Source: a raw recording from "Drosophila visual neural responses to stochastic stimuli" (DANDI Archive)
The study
The authors alter ion channel expression in single cell types of the fly motion-detection circuit and ask how the timing of excitatory and inhibitory inputs relates to the speed tuning of direction-selective T4 (light edges) and T5 (dark edges) neurons. Mi1 is one excitatory input to T4.

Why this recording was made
It is one of many sessions comparing manipulated and control flies. By its label, this female is a genetic control: Mi1 driver, no manipulation. T4 and T5 in the optic lobe of the living fly express GCaMP6f (brighter when calcium rises), imaged by two-photon at 930 nm. Left: fluorescence, fixed contrast. Right: dF/F against each pixel's 25th percentile in this clip, -53.2% (black) to +505.1% (white). The clip covers 0 to 59.69 s, 195 frames, each averaging 4 raw frames (about 0.31 s, assuming the stated 13 Hz; a header says 3 Hz). It is only the start of the session (raw frames 1-780 of 12762). The session included random gratings, but stimulus timing and content here are not stored. Stripes or uniform flicker are probably stray stimulus light. Stored frames appear motion-corrected; black margins and jumps may remain. Smoothed 1 px; orientation and scale unknown.
Question for this clip: does the fluorescence of the labelled neurons change during this minute and, if so, where, when and for how long?

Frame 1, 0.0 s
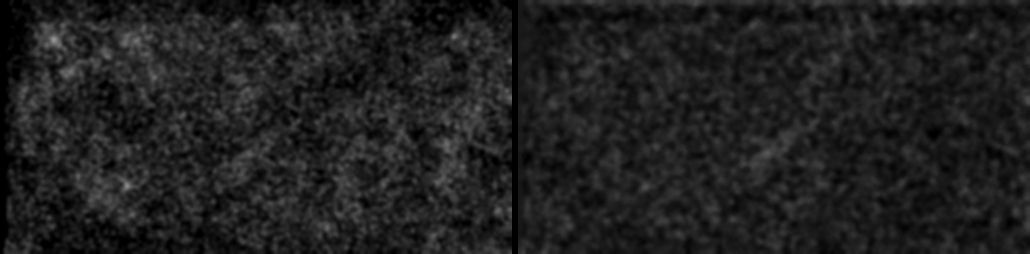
T4 and T5 neurons are the fly's first strongly direction-selective cells. From other work, T4 dendrites in the medulla compare spatially offset, differently timed inputs: excitation from Mi1 and Tm3, inhibition from Mi4, C3 and CT1, and glutamatergic, light-OFF input from Mi9. T5 makes a similar comparison for dark edges in the lobula. Both send axons to the lobula plate, where four subtypes sort into layers by preferred direction. The edge speed that best aligns these inputs should drive the largest calcium rise, so the study alters channels in input cells such as Mi1 to shift that timing. This control fly carries the Mi1 driver but no manipulation, so its input timing should be essentially normal.

At the start the labelled neurons look close to rest. GCaMP6f is dim across the neuropil, with slightly brighter patches near its edges that more likely reflect denser labelled processes or indicator level than activity, since most do not stand out in dF/F. One short oblique strip of neurites near the middle sits faintly above its own baseline. It could be a weak local calcium signal or the tail of an earlier one, but one noisy frame cannot separate that from photon noise or slight movement. Which neuropil or layer this is cannot be told from the frame.

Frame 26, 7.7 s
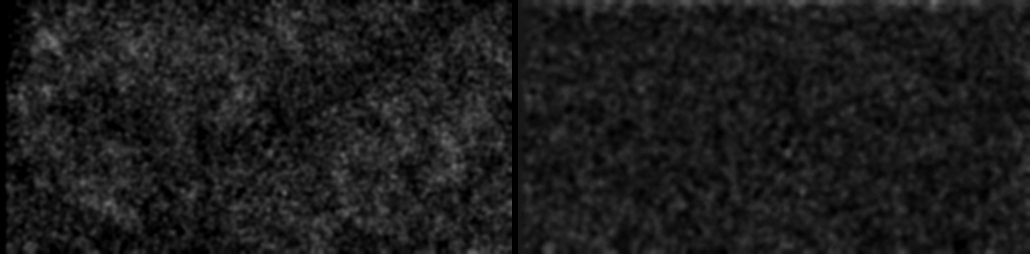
T4 and T5 settle to resting calcium over these first 7.7 s, after a brief residue of earlier activity. The whole field brightens by about 20% at 0.3 s and drains to baseline by about 4.6 s; such a diffuse signal could be stray stimulus light or out-of-focus neurites. At 0.6 s one small group of neurites near the edge brightens about 60% above the field and is mostly gone by 1.2 s. The faint oblique strip is also gone by then. The labelled patches stay in register throughout, so sideways movement is a poor explanation for either, and the tail of an earlier calcium response now seems more likely.

After that, dF/F is only grain that persists in no group of neurites. The steady patches support the earlier reading that they mark denser processes or more indicator. Quiet neurons would fit a lack of effective moving edges, but the stimulus is unknown, and weak or brief responses in single neurites could be hidden by photon noise.

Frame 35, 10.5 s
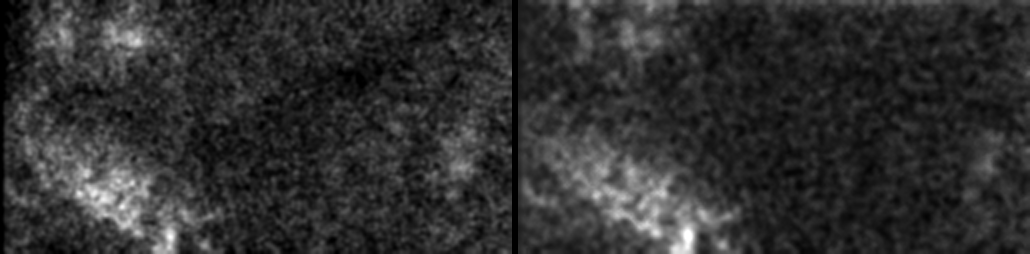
Groups of T4 and T5 neurites now leave rest and respond in turn, the first strong calcium activity of the clip. After a faint local rise at 8.0 s, GCaMP6f brightens by 8.3 s in a short strip of neurites on one side of the field, then by 8.6 s in a small patch beside it and in two patches on the other side. The strip fades by 9.2 s as the opposite patches strengthen. Those patches then weaken while, from 9.5 s, a thin neurite lights up at the margin of the first side, followed by its neighbours. By 10.2 s the activity fills a broad oblique band, and by 10.5 s a separate cluster has joined beyond it.

Over the same first second the whole field gains a diffuse brightness of about 20%, which may be stray light from a stimulus coming on. It cannot explain the local signals, which rise and fall at different times, and tissue movement is as poor an explanation. Neurons with neighbouring receptive fields lie side by side, so the staggered recruitment probably reflects edges crossing successive parts of visual space, with different direction-tuned groups answering. The unknown stimulus leaves that untested. Calcium clearance and indicator decay would prolong each signal beyond its synaptic input.

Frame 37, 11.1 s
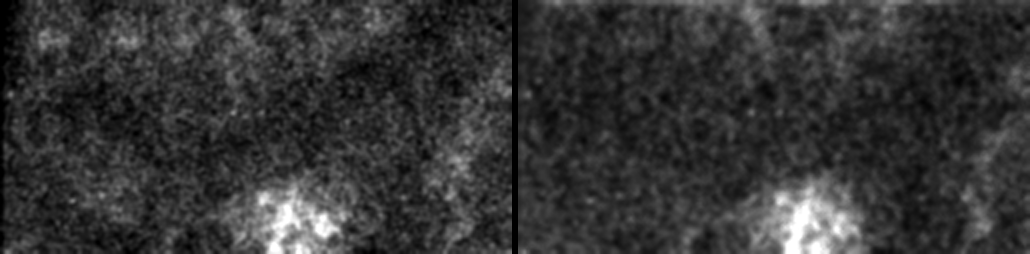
The calcium activity now passes from one group of T4/T5 neurites to the next, rather than growing in place. The oblique band that was active at 10.5 s falls almost to baseline within 0.6 s. Its neighbours take over, first as an arch of separate neurites at 10.8 s, then as a compact group at 11.1 s with dF/F near the top of the scale. On the opposite side of the neuropil the earlier patches also fade while weaker, thin processes brighten further along, in the same direction. A third strip, at the far side, lengthens more slowly.

This handover strengthens the retinotopic reading: an edge probably sweeps across visual space, exciting each column's neurons briefly, and two neuropils or layers may map it in parallel. Without stimulus timing, successive separate stimuli remain possible. The quick fall suggests that excitation ends soon after each group is driven, since GCaMP6f itself takes several tenths of a second to dim.

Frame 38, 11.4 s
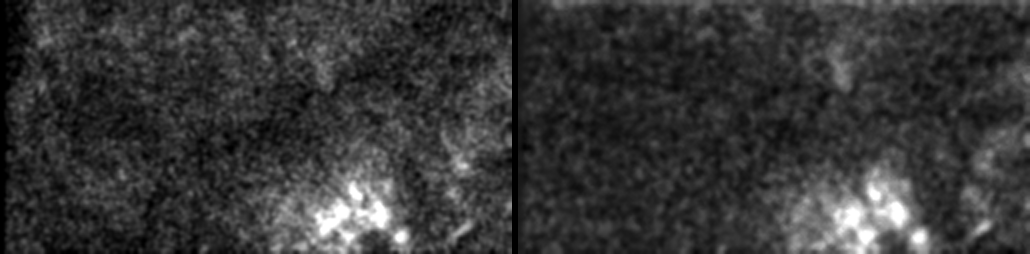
The calcium wave moves on by another step, from one set of T4/T5 neurites to the adjoining set. Within 0.3 s the group that was near the top of the dF/F scale falls to a diffuse, intermediate glow, while several discrete spots just ahead of it become the brightest. On the opposite side the thin process that was active at 11.1 s dims, and another lights up further along in the same direction. The strip at the far side stays in place but breaks into beads, with a new short bright process near its end. A shift of the whole tissue would have carried that strip along too, so movement does not explain the advance.

The parallel steps again fit an edge crossing neighbouring columns, mapped twice. The trailing glow is probably GCaMP6f and calcium still decaying in neurons whose excitation has passed. The discrete spots may be dendrites or terminals of single columns, but the scale is unknown.

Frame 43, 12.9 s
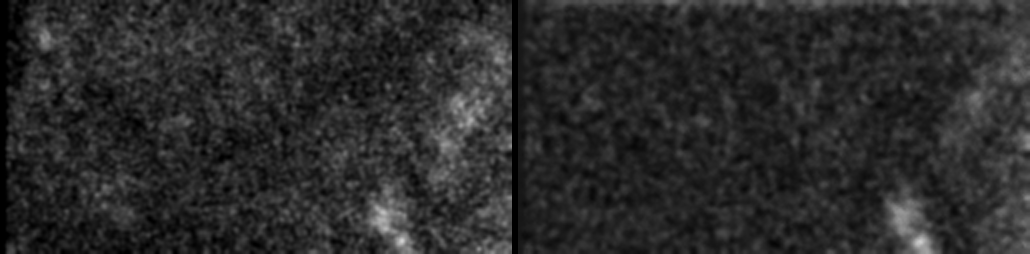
The calcium wave reaches the far side of the labelled neuropil and then begins to die away, leaving two groups of T4/T5 neurites fading in place. At 11.7 s activity concentrates in a compact, very bright group at the leading side of the earlier cluster, while a new group lights up beyond it. That second group passes its signal outward by 12.0 s to a thin strip along the far side, which peaks at 12.3 s and at 12.9 s still holds about half its peak. The weak process on the opposite side has gone by about 12.0 s. The sweep has crossed nearly the whole field in about 2 s.

The compact group drops by about a third by 12.0 s, then stays in place and fades slowly for almost another second. The earlier inference of brief excitation therefore does not hold for every group. These neurons probably had a larger calcium load to clear, or still receive drive, perhaps from an edge slowing, stopping or lingering in their receptive fields. The orderly end fits an edge leaving the imaged part of visual space, but stimulus offset would look similar.

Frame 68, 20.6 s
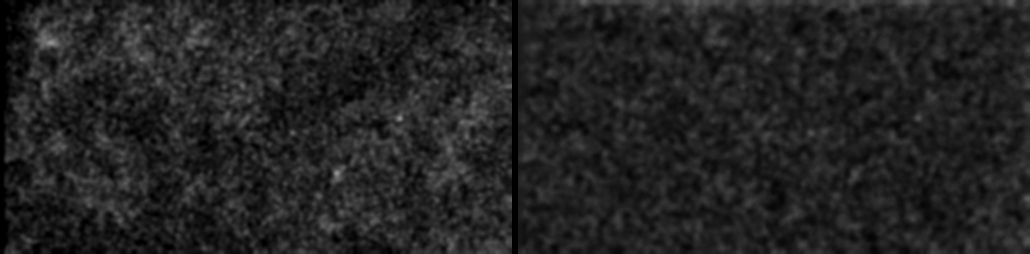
T4 and T5 lose nearly all their local calcium signals, closing an episode that began near 8 s and lasted roughly seven seconds, but the field does not return fully to rest. The lingering compact group loses nearly all its signal by 14.2 s, so its drive had probably ended by 12.9 s and calcium extrusion and indicator decay finished the job; a stationary edge would also fit, since motion detectors respond poorly to an edge that stops. The far-side strip fades to the surrounding level by about 15.7 s.

A diffuse brightness of about 19% above baseline remains over the whole field up to 20.6 s. It adds the same amount to dim and to densely labelled places, which calcium in the labelled neurites would not do, so it is probably stray light from a screen still bright.

One small group of neurites on the opposite side of the neuropil rises at 15.4 s and stays 30-70% above its surroundings until about 20.6 s, while the labelled tissue around it is steady. Five seconds in one place is too long for noise, so these neurons are probably under sustained local drive. No wave follows, as expected if nothing effective is moving.

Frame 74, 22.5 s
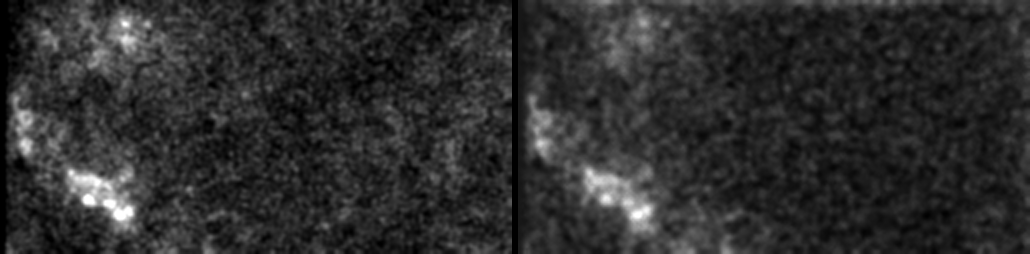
T4 and T5 neurons begin a second episode of calcium activity after about six seconds with no wave. Most neurites stay quiet until 21.5 s. A strip at the margin of the imaged neuropil then brightens at 21.8 s, on the side where the first sweep began, and by 22.2 s parts of it are near the top of the dF/F scale. By 22.5 s it has dropped to a moderate glow, while a beaded group further along the same curved band lights up and a weaker, diffuse patch appears across a quieter gap. This time no scattered local responses come before the sweep.

The rest of the neuropil stays at its earlier level, so a new flash of stray light or a whole-tissue shift is unlikely. The handover again suggests an edge driving neighbouring columns in turn, with the separate patch perhaps a second map of the same visual position. Because the strip lies at the image margin, the wave may have begun outside view. The renewed response shows that the earlier silence was not a lasting loss of responsiveness; it was probably a gap between effective stimuli, though their timing remains unknown.

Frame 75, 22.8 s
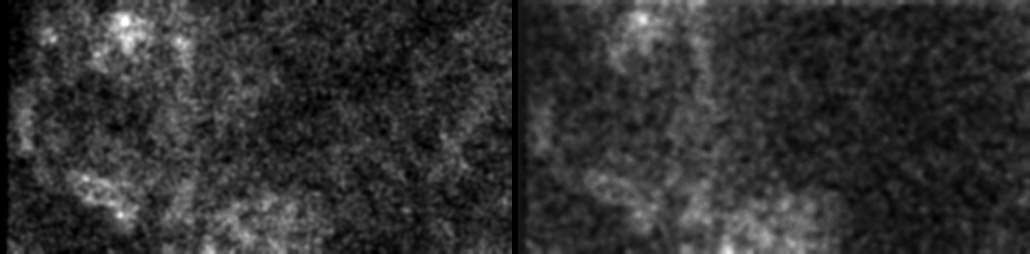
The second calcium wave leaves the margin of the imaged neuropil and moves inward, passing to new T4/T5 neurites in two places at once. Within 0.3 s the beaded group falls from near the top of the dF/F scale to a weak residual glow, and the marginal strip dims further. Just beyond the beads, a broader, more diffuse group lights up. Across the quiet gap, the patch that was faint at 22.5 s strengthens to a bright focus, and a faint, thin band appears alongside it, running toward the newly active group.

Fading and brightening together argue against tissue movement. The paired advance again fits an edge crossing neighbouring columns, mapped twice, and the steep fall suggests that drive to the beaded group has ended. The diffuse group may be many weakly driven fine processes. The thin band may be a row of columns or a layer being recruited, but at this strength stray stimulus light cannot be excluded.

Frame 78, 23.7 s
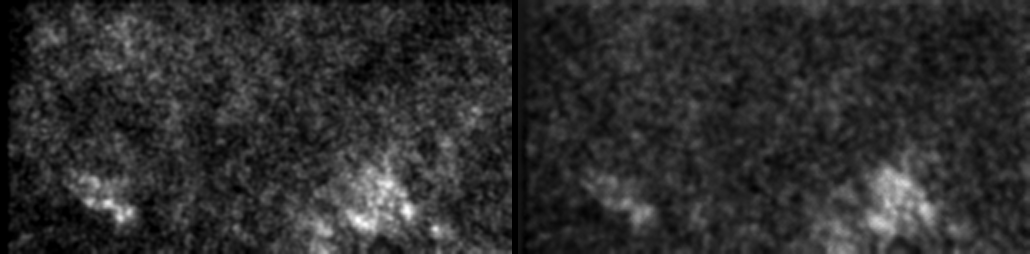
The calcium wave keeps moving through the T4/T5 neurites, and behind it a group that had already responded becomes active again. The diffuse group of 22.8 s strengthens by 23.1 s, with its brightest focus at the leading side. Activity then passes to a compact group by 23.4 s and to a broader one beyond it by 23.7 s, while the neurites behind fall almost to baseline.

Across the quiet gap, the bright focus fades by 23.1 s as spots and a thin curved process light up further along; these are nearly gone by 23.4 s. Because the faint band is replaced by this process further along, recruitment of successive columns now seems likelier than stray light.

The beaded group near the margin, dim at 23.1 and 23.4 s, brightens again in place at 23.7 s, about 1.2 s after its first response. Residual calcium could not rise again, so this is probably new drive from a following edge. If the stimulus is a grating, alternate light and dark edges could drive T4 and T5 in turn, but the label does not separate them.

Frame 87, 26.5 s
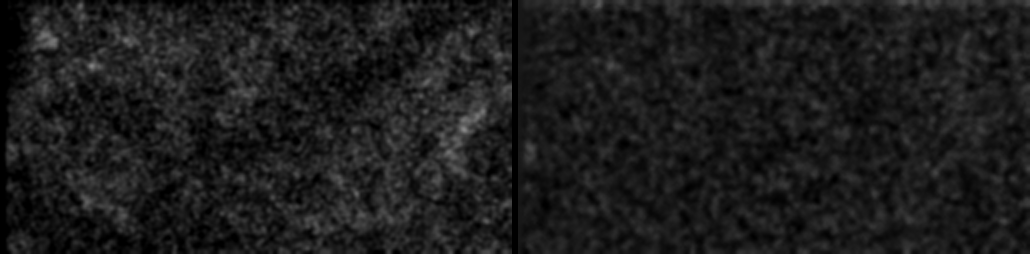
The second calcium wave reaches the far side of the labelled neuropil, and T4 and T5 then return to rest. By 24.0 s the broad group has fallen to a patchy, intermediate glow, while a compact strip beyond it becomes brightest, with a faint extension further along. By 24.6 s the broad group is near baseline and only weak signal remains at the far side. The first wave took the same route in the same direction, which suggests a shared retinotopic path. Both sweeps also cross the field in about 2 s, so an edge of similar speed probably drove each; the first episode lasted longer because local responses came before its sweep and two groups faded slowly after it.

The reactivated beaded group stays moderately bright in place through 24.6 s and fades by 25.2 s, without passing activity to its neighbours. That weakens my suggestion of a following edge, unless motion stopped or reversed there; a local light change is another possibility. The diffuse brightness that had covered the field since about 9 s also drains away, from about 24 s to 27 s, as would happen if the screen darkened behind the second edge. Afterwards dF/F is only grain near zero, and the far-side patch still visible in fluorescence at 26.5 s is mostly resting indicator.

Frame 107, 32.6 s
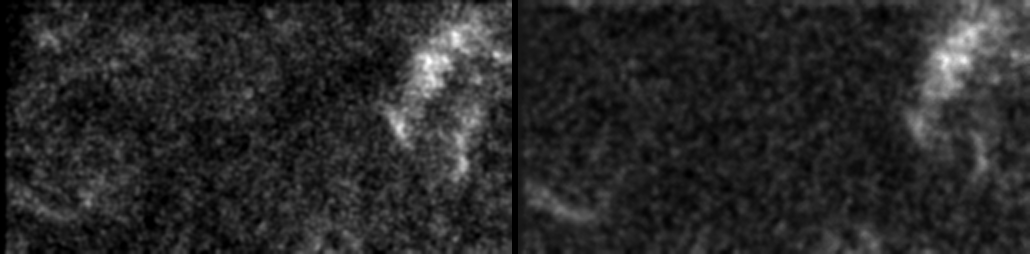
T4 and T5 enter a third episode of calcium activity after more than six seconds near rest, and this one starts from the opposite end. From 26.5 to 31.7 s, dF/F shows only grain. By 32.3 s a diffuse patch brightens at the far margin, where the first two waves ended, and a faint curved process appears across the neuropil, at the site of the strip that opened the first episode. By 32.6 s a broad oblique band has grown inward from that far margin, with parts near the top of the dF/F scale. A thinner strip beside it is moderately active, the curved process is weakly active, and a faint patch has appeared at another margin.

The centre stays at baseline, so stray light is unlikely to explain these separate responses. An edge now probably drives several retinotopic sites together, or differently tuned groups respond at once. A start at the far side suggests that the motion has reversed, so that neurons preferring the opposite direction answer.

This pause differs from the one before the second episode: then a diffuse brightness covered the field, whereas now the field is at its lowest level. The screen was therefore probably dark in this pause and bright in the earlier one.

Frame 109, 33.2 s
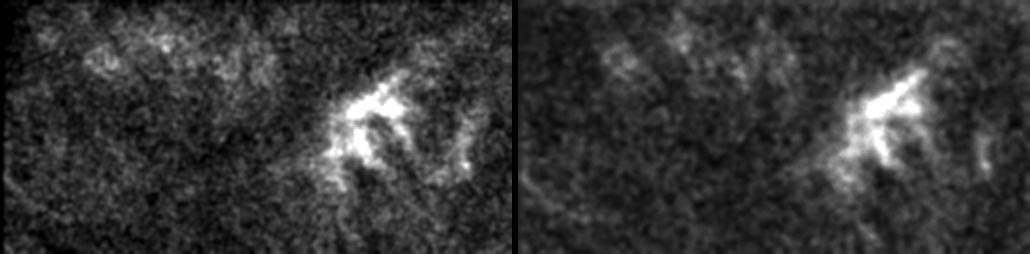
The third calcium wave resolves into a handover between adjoining T4/T5 neurites, running inward from the far side and so opposite to the first two waves. By 32.9 s the broad oblique band is fading and a compact group beside it saturates the dF/F scale. By 33.2 s the band is nearly at baseline, and that group has given way to a branched set with parallel prongs: the prong brightest at 32.9 s dims while its neighbour lights up further along. The active neurites also lie to one side of the route the earlier waves took. From other work, T4 and T5 of each preferred direction form a separate layer (PMC5582866), so a reversed edge should light a neighbouring set of neurites in this way, although the prongs' identity as single-column neurites is a guess.

Across the neuropil, the curved process dims as diffuse patches rise in a separate region, faintly at 32.9 s and more clearly by 33.2 s. They may be another retinotopic map or direction-tuned group joining in. Their patchiness argues against stray light, but a small focal shift remains possible. The thin strip beside the original band stays active in place, so its neurons are probably still driven or clearing calcium slowly.

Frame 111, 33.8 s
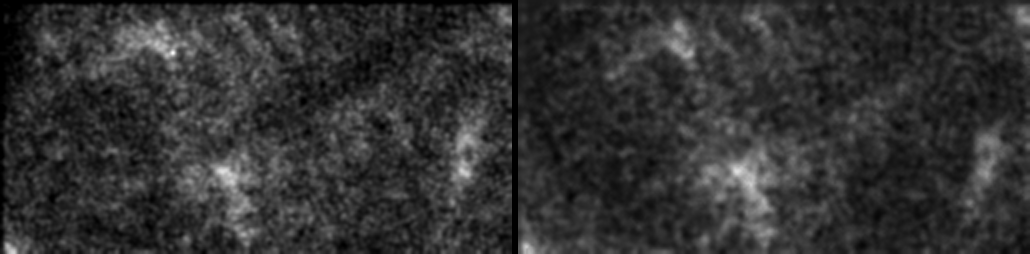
The third calcium wave moves on through two more groups of T4/T5 neurites, weakening as it goes. The branched set falls from near the top of the dF/F scale to a moderate glow by 33.5 s and almost to baseline by 33.8 s, so its drive was brief. A broad, diffuse group beyond it is active at 33.5 s, then a smaller focus with a short tail further along at 33.8 s. The direction holds, as expected for an edge crossing successive columns. The lower signal could mean weaker drive, or finer or partly out-of-focus processes.

Across the neuropil, the scattered patches give way to one curved process at 33.5 s, which is already fading at 33.8 s. That sequence favours local recruitment over a focal shift.

The thin strip brightens in place at 33.5 s, then dims. Slow clearance, which I offered at 33.2 s, cannot explain a rise, so its neurons probably received new drive, perhaps from a following edge. New signal at the image corners coincides with a shifted margin and may be movement.

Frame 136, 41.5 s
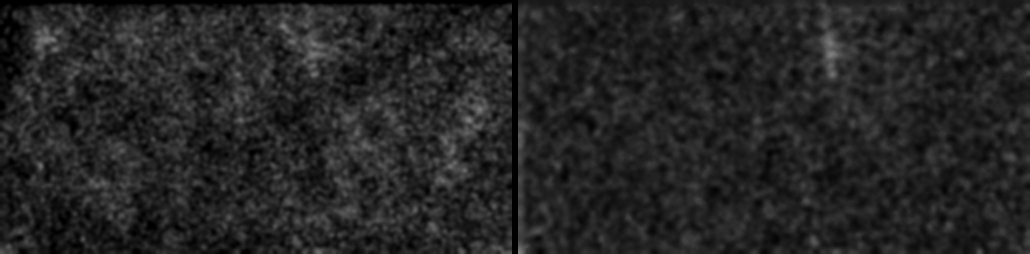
T4 and T5 finish the third wave on the side where the first two began, roughly five to six seconds after the episode started. The lower path passes through a group at 34.2 s and reaches a strip of neurites by 34.8 s. That strip then stays active in place, brightest at 35.1-35.4 s, and is nearly silent by 36.3 s. Across the neuropil a group further along brightens over the same second, peaks at 35.4 s and clears by about 38 s. The two paths therefore still advance in parallel, as a doubly mapped edge would predict. Both end groups outlast the brief peaks of the sweep, so they probably received longer drive, perhaps from an edge slowing or stopping there.

The thin strip fades by 35.1 s and is weakly active again from 35.4 to 36.6 s, perhaps new drive. One corner signal strengthens from 34.8 s and persists to about 38.5 s, which makes local activity likelier than the movement I suggested at 33.8 s, though its edge position leaves doubt.

A diffuse brightness of about 20% remains over the field, as after the first wave, and again it is nearly equal over dim and densely labelled places, so it is probably stray light from a bright screen. From 40.0 s a small neurite group rises and by 41.5 s is a thin process in the same place. It may be sustained local drive, or the onset of another episode.

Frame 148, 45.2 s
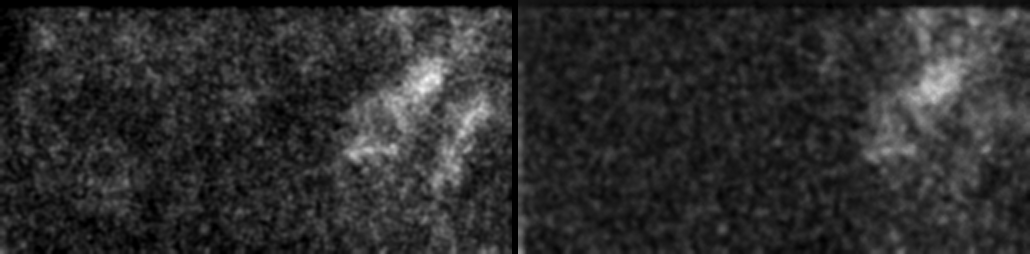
T4 and T5 enter a fourth episode of calcium activity, about seven seconds after the third died away, and it too starts at the far side. Apart from a faint spot at the margin, that side is still quiet at 44.6 s. At 44.9 s an oblique band at the far margin and the strip below it light up strongly, and by 45.2 s the band has moved inward as a broad group with a compact focus and weaker branches. The order is therefore like the third wave's, so an edge probably moves in that same direction again, this time without scattered responses beforehand. The second wave likewise repeated the first wave's direction. The parallel strip is conspicuous in fluorescence but less so in dF/F, probably because its denser labelling or higher resting indicator gives it a higher baseline.

The other half of the neuropil stays silent, so stray light is unlikely to explain the band.

The thin process seen at 41.5 s stays active in place through 42.8 s, then fades to a faint trace by 44.6 s without recruiting neighbours. It was therefore probably separate local activity, from weak sustained drive or spontaneous input, rather than the onset of this episode.

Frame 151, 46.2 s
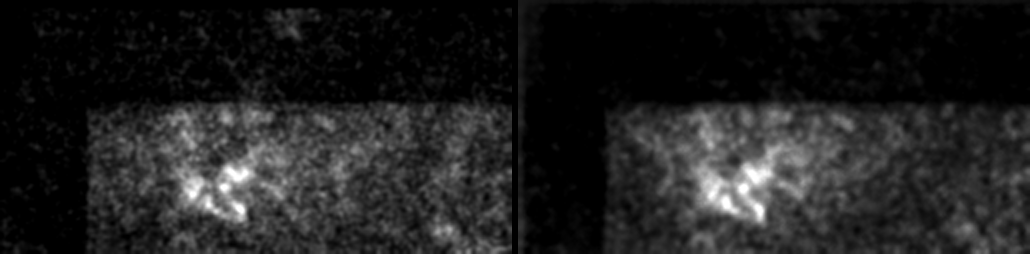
The fourth calcium wave sweeps through successive groups of T4/T5 neurites, brightest in small clusters and moving in the same direction as the third. By 45.5 s the broad oblique group is fading and a beaded chain at its leading end approaches the top of the dF/F scale. By 45.8 s the chain has given way to a diffuse patch with discrete spots further along, and by 46.2 s a branched cluster ahead of it dominates. At the neuropil margin, a second group also brightens by 45.8 s, ahead of fainter signal at 45.5 s, so two paths again advance together, as a doubly mapped edge would predict.

The parallel strip fades in place by 45.8 s, so its brightness at 45.2 s included a brief calcium rise, not just dense indicator.

At 46.2 s the tissue jumped and its lost margins are blank, so the second path cannot be followed there. The stored images had been shifted back, so the visible cluster should lie close to its true place and its advance is probably not produced by the jump, though out-of-plane movement cannot be excluded.

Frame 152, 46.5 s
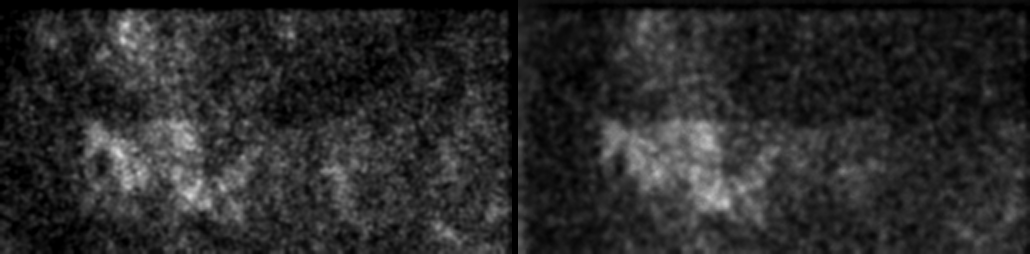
The fourth calcium wave takes another step and becomes broader and less intense. Within 0.3 s the branched cluster's discrete spots drop from near the top of the dF/F scale, and moderate activity now fills a set of T4/T5 neurites further along in the wave's direction, with two stronger portions joined by diffuse signal. Part of that glow is probably calcium and indicator decay in neurons whose drive has ended, and its leading part is newly recruited neurites.

Across the neuropil, a patch near the margin is now active too, at a matching position along the sweep. It reads weak in dF/F because the outer part of this image still lacks some of its signal after the jump, so its calcium rise is underestimated. The parallel advance therefore continues, as a doubly mapped edge would predict. The same loss dims the background there, so levels either side of the seam cannot be compared.

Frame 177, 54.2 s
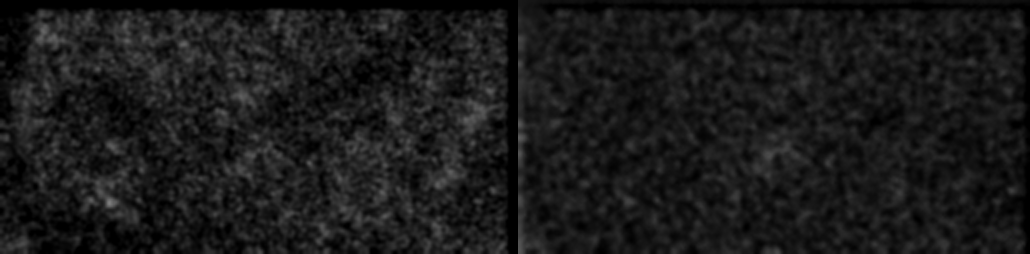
T4 and T5 complete the fourth sweep, then pass through a diffuse late phase before returning to rest. At 46.8 s both paths reach the side of the neuropil where the first two waves began, lighting two oblique groups that meet in an arc, and the field is crossed in about 2 s as before. The arc has collapsed by 47.1 s. From 47.4 to 48.9 s weak signal spreads in patches over much of the neuropil, and a separate far-side patch brightens briefly at 48.3-48.6 s. Patches that rise at different times favour local responses, though focal movement may contribute while the resting pattern looks blurred.

One weakly active group of neurites near the middle outlasts the rest. It is 30-60% above its surroundings through most of 49-51.1 s and then flickers faintly in the same place, as a short oblique process or spot, up to 54.2 s. Several seconds is too long for GCaMP6f decay alone, so these neurons probably received late, weak drive.

The diffuse brightness of the field drains away between about 48 and 52 s, as it did after the second wave. A screen darkening behind this edge would explain both. The quiet that follows fits another pause between effective stimuli.

